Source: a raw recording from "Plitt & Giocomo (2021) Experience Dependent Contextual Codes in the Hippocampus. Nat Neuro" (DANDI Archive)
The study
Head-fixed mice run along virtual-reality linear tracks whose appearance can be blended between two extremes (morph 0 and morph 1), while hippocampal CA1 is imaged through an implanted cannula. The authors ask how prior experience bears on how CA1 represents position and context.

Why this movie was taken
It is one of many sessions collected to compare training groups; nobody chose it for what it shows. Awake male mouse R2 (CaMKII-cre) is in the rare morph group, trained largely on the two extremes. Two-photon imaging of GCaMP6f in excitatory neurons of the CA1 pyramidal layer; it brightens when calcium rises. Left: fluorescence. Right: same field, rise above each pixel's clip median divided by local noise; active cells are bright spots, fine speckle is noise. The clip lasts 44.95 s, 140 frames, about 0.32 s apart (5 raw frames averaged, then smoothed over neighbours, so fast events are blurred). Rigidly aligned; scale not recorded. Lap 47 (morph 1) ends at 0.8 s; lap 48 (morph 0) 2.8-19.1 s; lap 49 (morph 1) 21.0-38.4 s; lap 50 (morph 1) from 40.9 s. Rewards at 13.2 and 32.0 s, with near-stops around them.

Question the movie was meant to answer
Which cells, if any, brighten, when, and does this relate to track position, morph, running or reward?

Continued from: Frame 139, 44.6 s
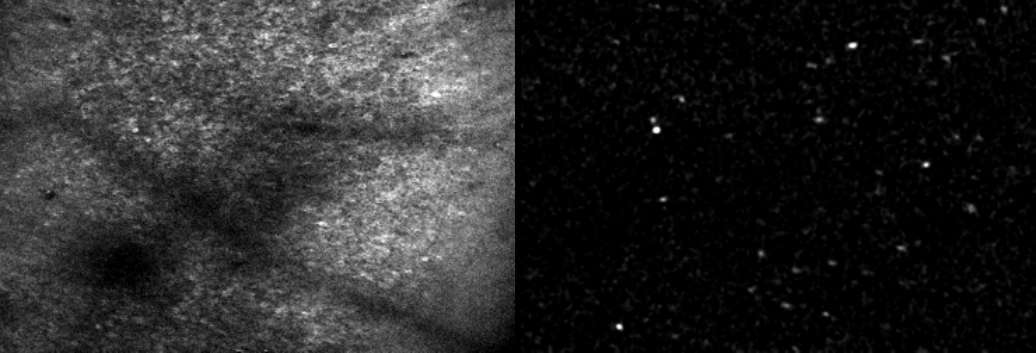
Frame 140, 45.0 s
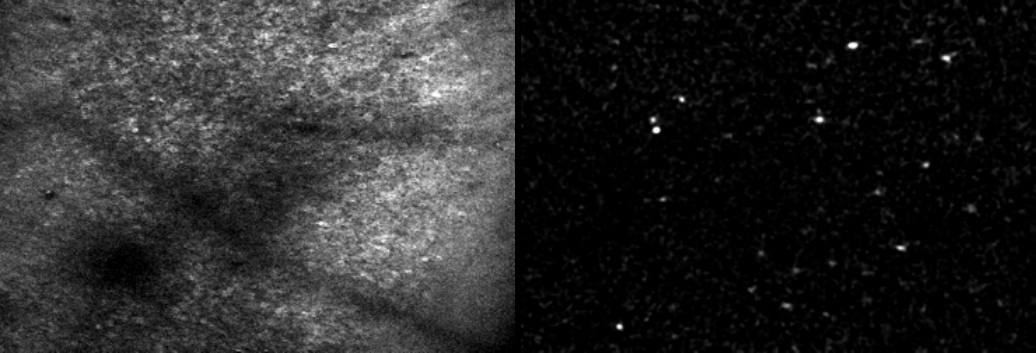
CA1 adds new neurons to the active set as the clip ends about 4 s into lap 50, in morph 1, while most of the cells already firing stay raised. Of the four somata bright at 44.6 s, one near the top of the field strengthens slightly and two hold, probably still spiking, while the fourth dims as calcium begins to clear. Two cells that were faint at 44.6 s are now strong, and two or three others rise more modestly. Nearby cells change differently, so focus shift alone is an unlikely cause.

One of the two newly strong cells appears to be the soma that stayed active through the 32.0 s reward stop. The mouse is now running fast, at about 56 cm/s, and has only passed the middle of the approach, near 200 cm, so this cell does not signal stopping alone. It may have a second field, or follow anticipation, since licking resumed at 44.0 s. The overlap of old and new cells would fit neighbouring place fields swept in succession, but no later frame shows how long the new rises last.

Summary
CA1 pyramidal neurons fire sparsely, and GCaMP6f reports the calcium each soma gains during spiking. Throughout the clip, activity passed between small, scattered sets, often about a dozen clear somata or fewer. Most rises lasted 1-2 s and overlapped. One set replaced another around the first gap (0.8-2.8 s), then turnover continued through lap 48 in morph 0 to the reward at 13.2 s. Activity thinned by 16.2 s, with the mouse almost still, and returned in other cells from 16.5 s.

Lap 49, in morph 1, showed similar turnover from 21.3 s. One soma stayed active from 28.5 to 31.4 s and faded around reward; another held from 31.7 to 34.6 s. Cells returned from 34.6 s as running resumed. The gap after lap 49 then repeated much of the gap after lap 47, and lap 50 repeated the early part of lap 49, often cell for cell and in order.

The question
Largely yes for position, partly for morph. By 44.0 s, 17 of about 35 clear cells in lap 50 had fired over the matching stretch of lap 49 (about five expected by chance), peaking in nearly the same order and within roughly 10-15 cm. Only five had fired over that stretch of lap 48, no more than chance. Several late lap 47 cells also returned late in lap 49, but not late in lap 48. This is what place cells that differ between morphs would do. With one full morph 0 lap, unreliable firing cannot be excluded. Speed stayed near 40 cm/s around each lap boundary, so running alone does not explain the sequence. Near-stops thinned activity, and no general reward burst appeared; one soma fired before both rewards.

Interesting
1. The gaps after laps 47 and 49, both morph 1, shared about twelve cells in similar order, while the gap after lap 48 shared few with either. Activity between laps may still reflect the track just left. Fairly sure of the repeat, unsure of the cause with three gaps: compare many gaps sorted by preceding and following morph.

2. One soma stayed active for about 3 s before the second reward, another through the stop (31.7-34.6 s). They could be place cells held in their fields, or cells tied to reward, as some CA1 cells are when reward moves (PMC12229899). The second apparently fired again at 45.0 s during running, so stopping alone does not explain it. Sure of the persistence, unsure of its meaning: move or omit reward while tracking the same cells.

3. Close neighbours often differed in timing: an abutting pair handed over at 26.5-27.5 s, and a tight cluster was staggered at 36.5-37.8 s. This suggests independent tuning, in line with the lack of local place-field clustering in CA1 of freely moving mice (PMC12933062). Fairly sure of the timing, less that each spot is one cell: segment somata, correct for neuropil and compare pairwise correlations with distance over many laps.

